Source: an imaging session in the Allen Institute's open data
# A motor cortex neuron earns water by joining its neighbours' bursts, until the bursts thin out

For twelve minutes, one neuron in a mouse's motor cortex controlled a water spout. The mouse won about half of its early trials, then nearly all of them, then fewer than half. The rule never changed, and the neuron's largest events were as big at the end as at its best.

The fall was not simply the rise in reverse. The neuron belonged to a group of cells that fired together in short bursts. Success came as it joined more of those bursts, especially the weak ones. Failure came when the group slowed, producing longer bursts at little more than half the earlier rate, and the neuron again sat out most weak ones. In this session, reward depended both on how readily a cell was recruited and on how often its circuit was set going.

## The circuit and the task

Layer 2/3 of primary motor cortex is a network of interconnected pyramidal cells. It combines input from sensory cortex, frontal cortex and thalamus, and passes the result to the deeper layers that command movement. A brain–computer interface lets the experimenter decide exactly which of these cells matters for reward. Mice learn such a task within minutes, and the chosen cell, called the conditioned cell, usually increases its activity more than its neighbours do (Daie and colleagues, 2026, bioRxiv preprint).

Here, 42 hand-picked cells were imaged about 19 times a second, 125 µm below the surface, near the top of layer 2/3. The mouse was a three-month-old female carrying the red calcium indicator jRGECO1a, which in such mice labels mainly pyramidal neurons (Dana and colleagues, 2018, PLoS One). She had also been injected with a virus to label noradrenaline axons from the locus coeruleus. The signals described here behave like separate cortical cell bodies and are taken to be such, so they are not a measure of noradrenaline. Activity is given as the percentage by which fluorescence exceeds a cell's resting level.

Each trial began with a tone, with the spout withdrawn by 7 mm. Whenever the conditioned cell rose about 60% above rest, the spout stepped closer, faster for stronger activity and with a delay of about 0.1 s. Eleven steps within ten seconds brought it into position, and a lick then released water. The mouse won 49 of 73 completed trials. Her earlier training is not documented, and her body movements and pupil were not recorded.

## Control was gained in three minutes and lost before eight

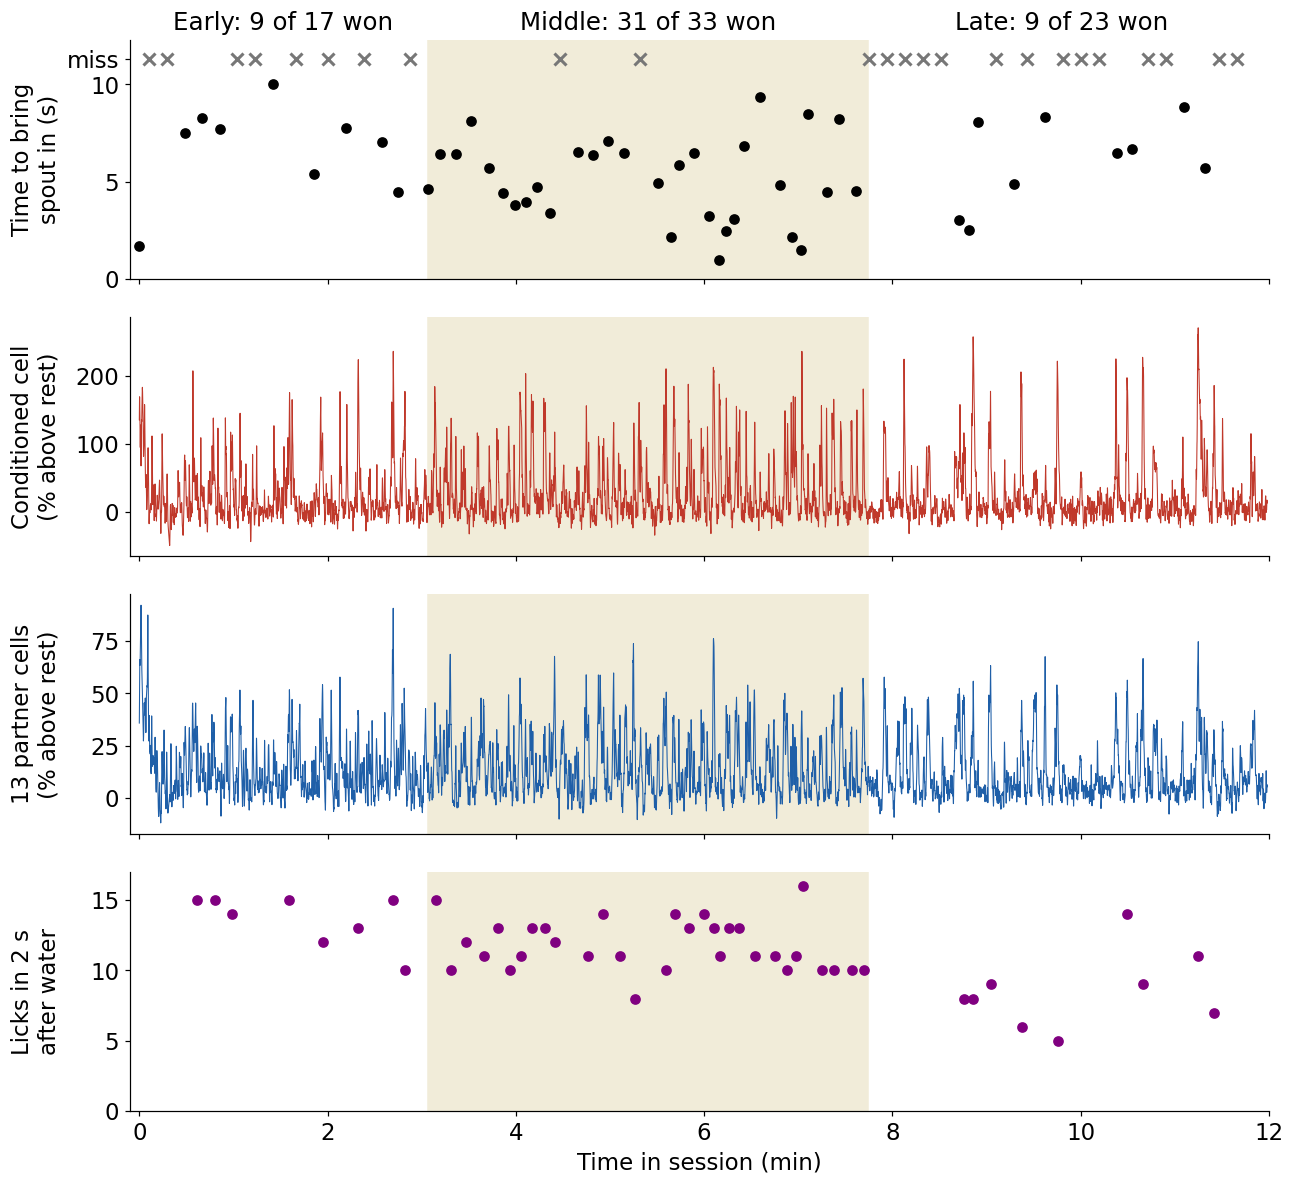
The session falls into three stretches. The mouse won 9 of the first 17 trials, 31 of the next 33 and 9 of the last 23. Outcomes shuffled in time divide this sharply only about twice in a thousand tries. On winning trials, the median time to bring the spout in went from 7.5 s to 4.8 s and back up to 6.5 s. The conditioned cell moved the spout 0.9 steps per second early, 2.0 in the middle, and 0.9 again late.

With a fixed threshold, a cell that merely brightened and dimmed could imitate learning and forgetting. This cell's resting brightness was about 7% higher in the middle than at the start, and later fell partway back. That helped: at its starting brightness it would have won an estimated 23 to 28 of the middle trials instead of 31. But its above-threshold output during trials was about 2.4 times greater in the middle than in either other stretch, and still about twice as great with its resting level held constant. Nor had the cell faded or slipped out of focus. Its three largest late events averaged about 250% above rest, against 220% in each earlier stretch. Its activity had changed, and the neighbouring cells show how.

## A third of the cells form one bursting ensemble

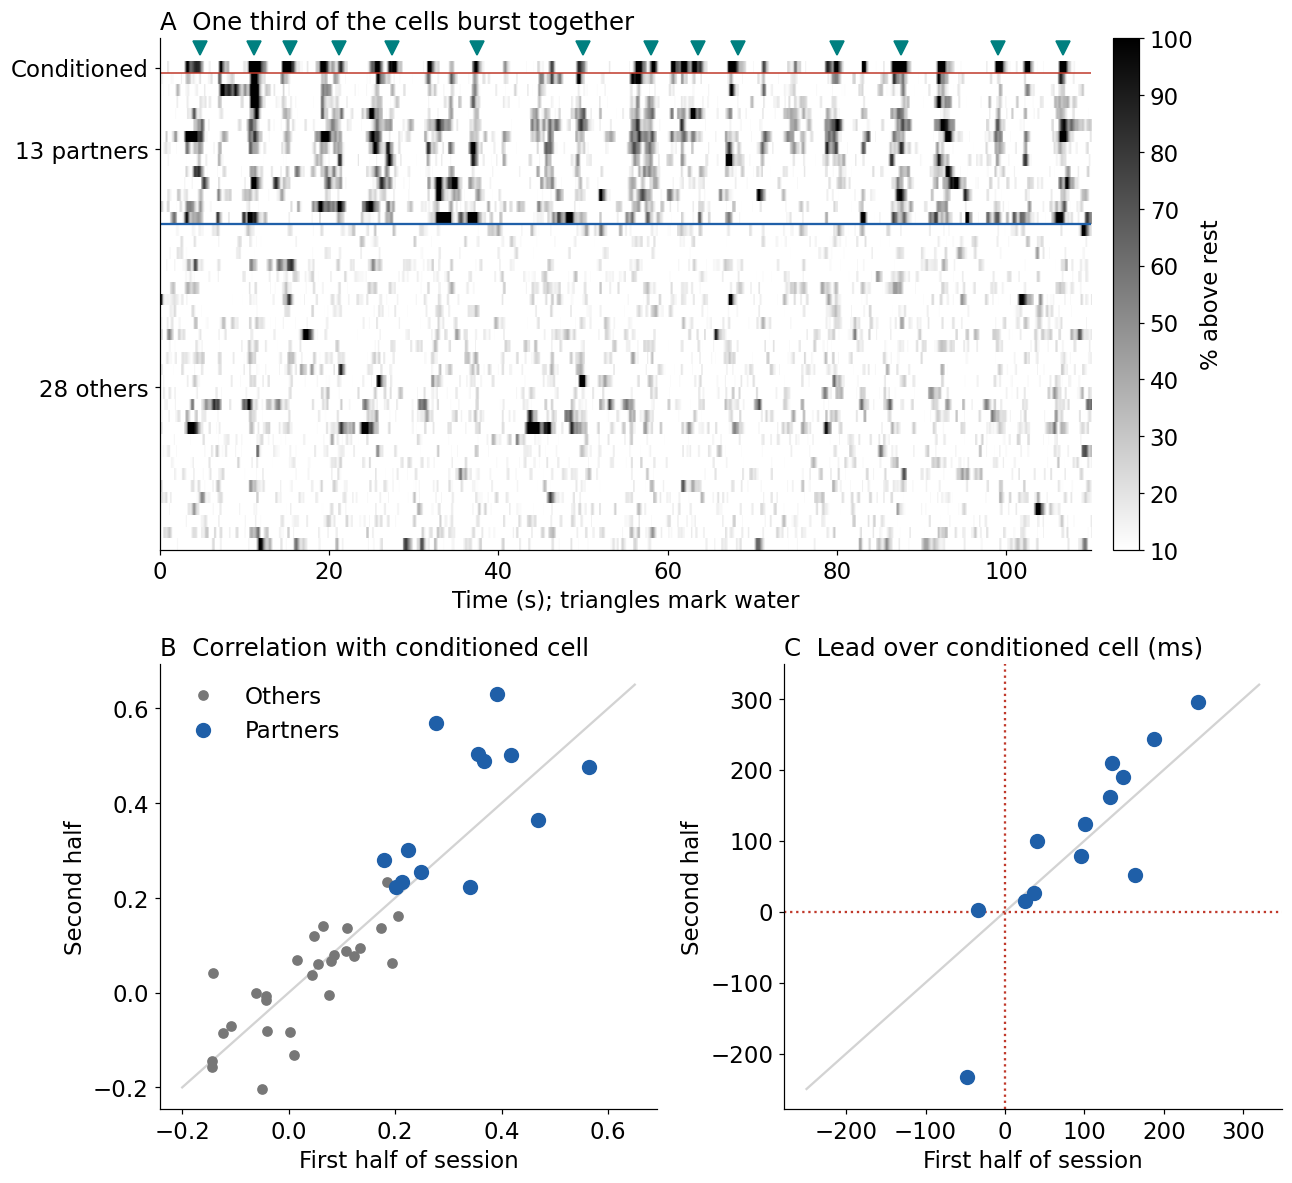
Most cells were quiet most of the time. The median cell produced 2.6 detectable calcium events per minute, with a range from 0.5 to 13. A typical event rose 73% above rest and lasted 0.66 s at half height. The indicator itself decays by half in under 0.2 s in such mice (Dana and colleagues), so these events probably represent volleys of spikes, and isolated spikes will have been missed. The typical pair of cells was nearly independent, with a correlation of 0.08.

Against this background, 13 cells rose and fell with the conditioned cell. These partners had correlations with it of 0.21 to 0.53 after the glow common to the whole field was removed, whereas chance rarely exceeded 0.08. Together with the conditioned cell, which was the most active of all, they made up one third of the sample and produced two thirds of its events. They form the strongly coupled end of a continuum, with no sharp border.

The partners produced 201 bursts, defined as clear peaks in their average activity. A typical burst contained detectable events in only four of the 13, so the same pool supplied a changing cast. Of the conditioned cell's events, 82% fell within half a second of a burst, against 31% expected by chance. The partners predicted 56% of the variance in its activity in held-out stretches of the session. The other 28 cells predicted 20%, and the common glow only 6%. No two signals shared enough frame-to-frame noise to be the same cell counted twice.

The bursts were not simply the cortical trace of drinking. In 121 of the 201, no lick touched the spout within a second either side, although licks that fell short of it would have gone unrecorded. Away from recorded licks, the conditioned cell still tracked the partners' average with a correlation of 0.65.

The probable mechanism is a shared input, perhaps amplified by excitatory connections among the members. That input could well accompany a movement of the forelimb, whiskers or trunk. Whatever its source, the spout was in effect reading out a group of cells through one of them.

## The conditioned cell fires late in the burst

The ensemble has an internal order, shown in panel C above. Nine of the 13 partners led the conditioned cell, by 70 to 260 ms. Three were within about 30 ms of it, and one trailed. The median lead was 110 ms, and it stayed the same when the lingering tail of the calcium signal was discounted. The order was also reproducible: the partners' leads in the two halves of the session had a rank correlation of 0.87.

This order argues against the idea that the partners were just responding to the sight, sound or touch of the moving spout. Most were active before the conditioned cell, which in turn was active before the spout moved.

The delays are far too long for a single synapse. They suggest activity that builds over a few hundred milliseconds, in the local network or in its input, and recruits cells in turn. The conditioned cell may need more accumulated drive than most, or may be tied to a later part of a movement. Differences in how quickly cells turn spikes into fluorescence could also contribute, as could up to 50 ms from the order of scanning, and timing alone does not show that the leaders excite the followers.

## Success came from a bigger share of the bursts

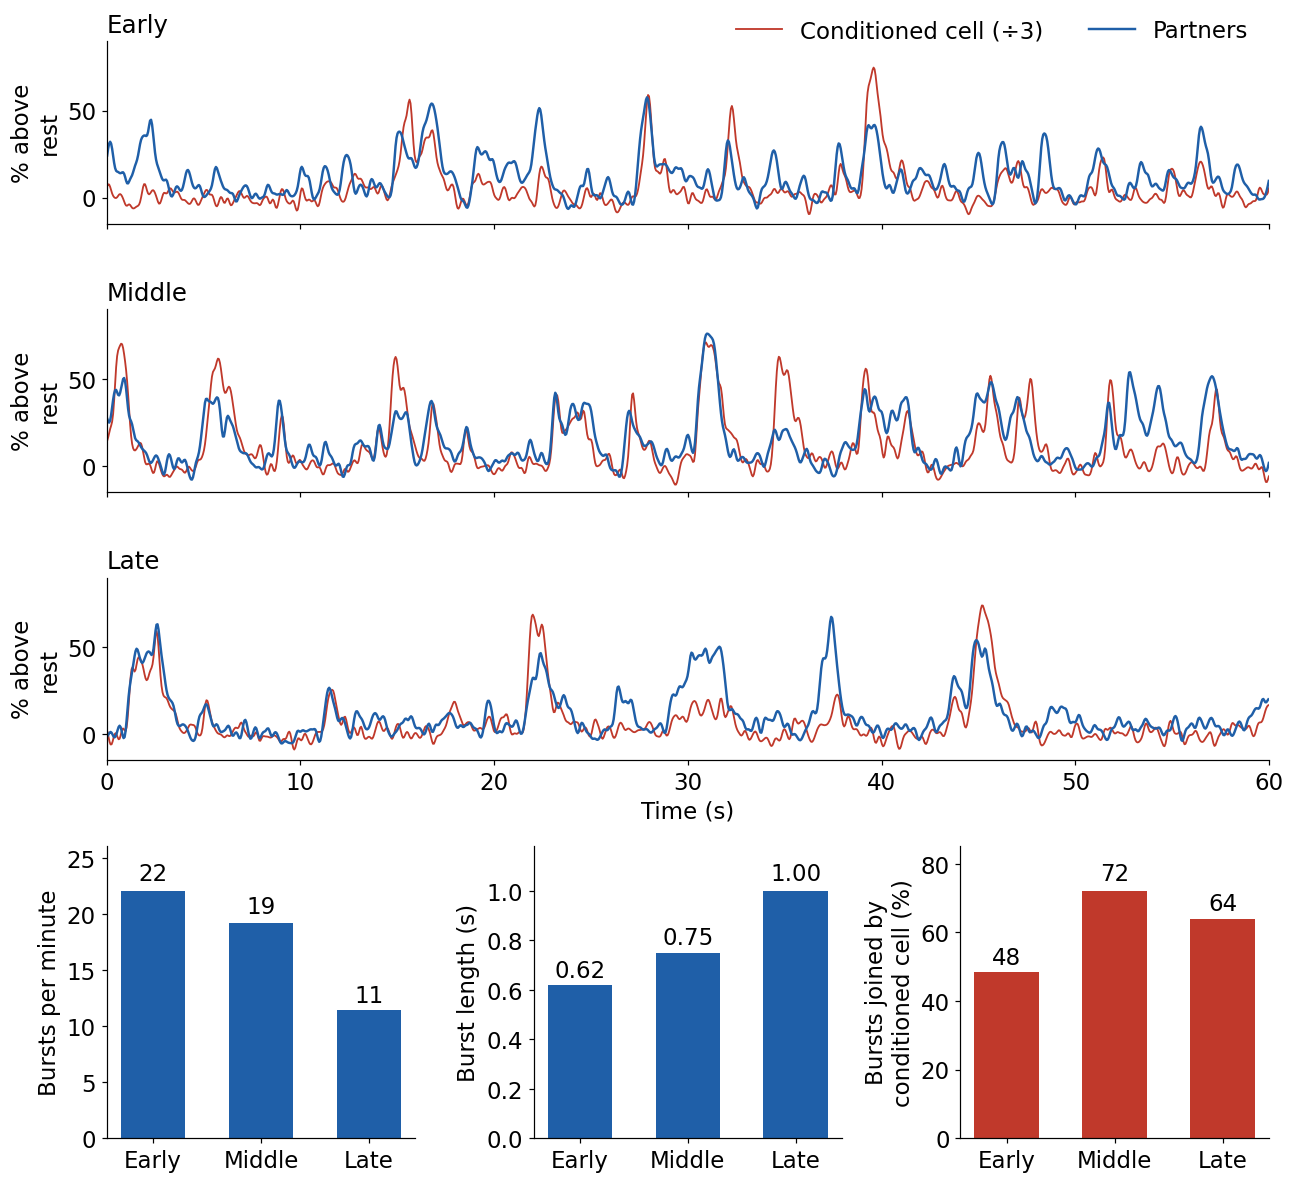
One way to win more often would be to set the ensemble going more often. That did not happen. The partners burst 22 times a minute in the early stretch and 19 times a minute in the successful middle stretch.

Instead the conditioned cell joined more of the bursts: 31 of 64 early (48%) and 65 of 90 in the middle (72%). The gain lay in the weaker half of the bursts, of which it joined 33% early and 67% in the middle. It joined about three quarters of the strong ones all along. Its average activity during a burst rose from 44% to 72% above rest, while the partners' average rose only from 25% to 29%. The increase held for bursts of equal strength (p = 0.003). It also held when the first 80 seconds, during which the recording skipped many frames, were set aside. Because the three stretches were defined by success, some difference in this cell is expected. But its activity per burst also rose with time across the whole session, without reference to any boundaries (rank correlation 0.26).

The change was selective, though not exclusive. The conditioned cell's burst activity grew 1.6-fold and the median partner's 1.2-fold. Two partners that had no control over the spout grew 1.7- and 1.8-fold.

Daie and colleagues found that learning this task alters effective connections within layer 2/3. Strengthened input from the ensemble, or a rise in the cell's own excitability, would let weaker bursts recruit it. Both are hypotheses. The mouse could equally have shifted towards a movement that happens to favour this cell. With no unrewarded comparison period, the session cannot prove that reward caused the change.

## Failure came when the ensemble slowed

Late in the session the bursts fell from 19 to 11 a minute, and the conditioned cell's own events fell with them, from 17 to 9 a minute. The median interval between bursts grew from 3.1 to 4.5 s, and the longest reached 15 s, more than a whole trial. The cell still joined 64% of bursts, and its average activity in them was 74% above rest, as high as in the middle stretch. But those averages rest on strong bursts, which now made up nearly two thirds. It joined only 5 of the 17 weak ones (29%), no better than at the start and worse than in the middle (p = 0.01).

As the bursts became rarer they became longer, lasting a median of 0.62 s early, 0.75 s in the middle and 1.0 s late. The time over which the partners' average stayed similar to itself more than doubled, from 0.38 to 0.83 s. This slowing progressed through most of the session (rank correlation with time 0.89 over ten consecutive segments), so it had begun while the mouse was still improving. A circuit that started out flickering almost continuously ended up alternating between quiet spells and large surges, while its mean activity slipped only from 14% above rest in the middle to 12% late.

Late wins therefore rested on unusually large events. Around the moment of reward, the conditioned cell averaged 175% above rest late in the session, against 99% in the middle. Much of that was wasted: 48% of its late above-threshold output came after the spout had arrived or between trials, against 35% earlier.

The slowing was not just a by-product of receiving fewer rewards, since burst rates away from any reward showed the same decline, at 22, 17 and 10 a minute. A general change in the indicator is also unlikely. Events in the other 28 cells lasted about 0.7 s in all three stretches.

The likeliest cause is a change in the animal's state. Licks in the two seconds after water fell from an average of 13.6 early (omitting the first win, which drew only four) to 8.6 late, as would be expected with waning thirst or vigour. Yet the mouse had not abandoned the task. She licked within 0.3 s of the spout's arrival on all 49 wins, including the last. She may have gone from frequent small movements to occasional long efforts, through fatigue or as a change of strategy.

Other work shows that mice move between engaged and disengaged states that track arousal and uninstructed movement (Hulsey and colleagues, 2024, Cell Reports). Noradrenergic and cholinergic axons across the cortex follow those same variables (Collins and colleagues, 2023, eLife). A decline in such input could make bursts harder to start, but that is a guess which these signals cannot test.

## Membership lasted while the members' weights changed

Through the rise and the fall, much the same cells stayed together. The 41 neighbours' correlations with the conditioned cell in the first half of the session predicted those in the second half closely (r = 0.89). Of 13 cells that qualified as partners on the first half alone, 12 qualified again in the second.

Their contributions were less fixed. Six partners became significantly more active per burst as the session went on, three of them by more than the strengthening bursts would explain, and two became less so. One cell joined 55% of early bursts and 61% of middle bursts, but only 9% of late ones. Another climbed from 16% to 37% to 47%. The late bursts were thus made of a different mixture of cells, as well as being slower.

A lasting pattern of connections could set who belongs, while a changing input sets who dominates. Slow drift of the focal plane is a real rival for any single cell, because the field dimmed by about 7% late in the session. It fits these two examples poorly, though. The cell that dropped out kept its resting brightness to within 2%, and the cell that gained grew dimmer at rest.

## The ensemble pauses after wins and after misses

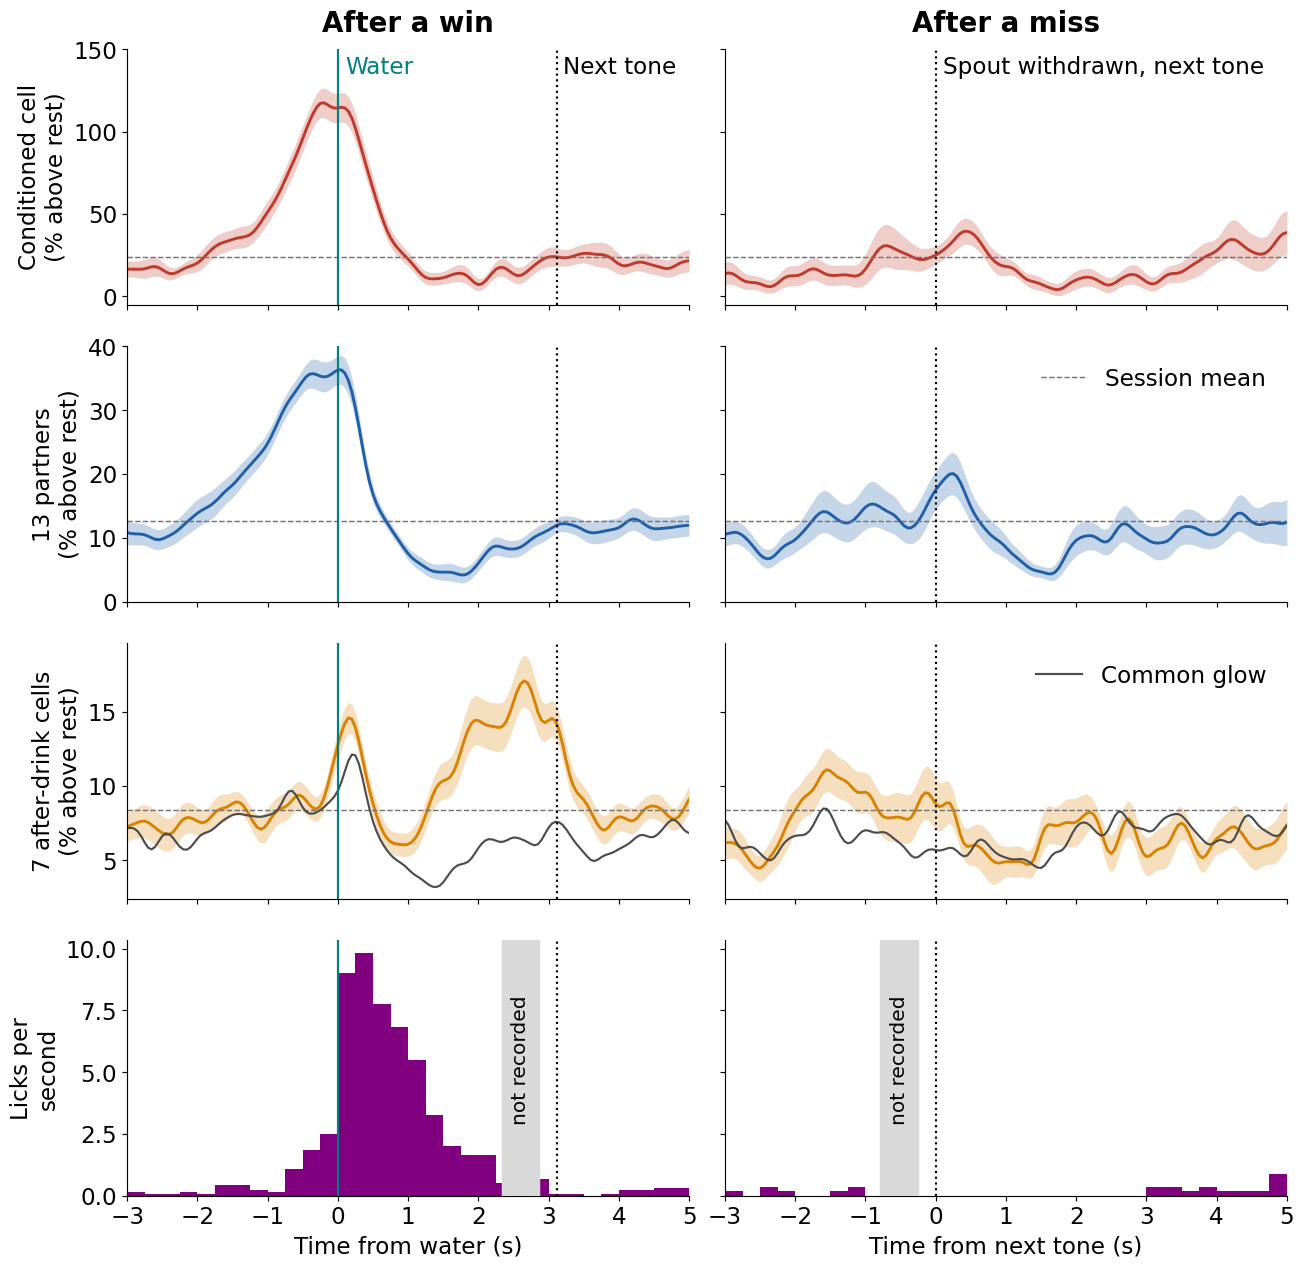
In the second before water, 25 of the 42 cells were more active than usual and three were less active. For the conditioned cell this rise is guaranteed by the task, and its partners inherit it. What followed was not guaranteed. The partners fell from 33% above rest before water to 5% between one and two seconds afterwards, well under their session average of 13%. Their activity was already dropping steeply while licking was at its fastest.

This was more than the usual aftermath of a burst. Between 1.2 and 2.2 s after a large event in the conditioned cell, the partners stood at 7.5% if water had come and 14% if it had not (p = 0.004). The conditioned cell itself showed no such difference. Some of the dip was shared by the whole field: 21 cells dipped significantly, but only seven did so beyond the common glow.

The pause did not need water. After a miss, the spout withdrew and the next tone sounded, and one to two seconds later the partners stood at 6% (23 trials, p = 0.005 against nearby moments). The same tone after a win brought no dip. Nor did the tone reliably start bursts: only one cell rose significantly in the second after it, and that cell had begun to rise beforehand. The simplest reading is that the end of an attempt, won or lost, interrupts whatever action drives the ensemble, by withdrawing its input or by recruiting local inhibition.

Seven cells, none of them partners, became active two to three seconds after water, as licking waned. Their brief peak at the water itself was shared by the whole field. In the second before the next tone they averaged 15% above rest after a win and 8% after a miss. They fell back once the spout withdrew and the tone sounded. The effect is small, but cells picked on half of the rewards usually repeated it on the other half.

These cells resemble the pre-trial neurons that Daie and colleagues link to preparation and learning. Here, however, their activity did not predict how fast the next trial was won, and it weakened over the session. They could as easily reflect swallowing or a return to resting posture.

## What this session adds

Hit rate alone would suggest that this mouse learned and then returned to where she began. The cells show that the two poor stretches were different. Early on, the ensemble burst often, but the conditioned cell missed half of the bursts. Late, the cell fired hard in strong bursts, but the ensemble came into action only half as often. Success lay in between, when bursts were still frequent and even weak ones recruited the cell. This is one neuron in one mouse, seen among a small chosen sample of its neighbours. It nevertheless shows that similar performance can hide quite different states of the circuit.

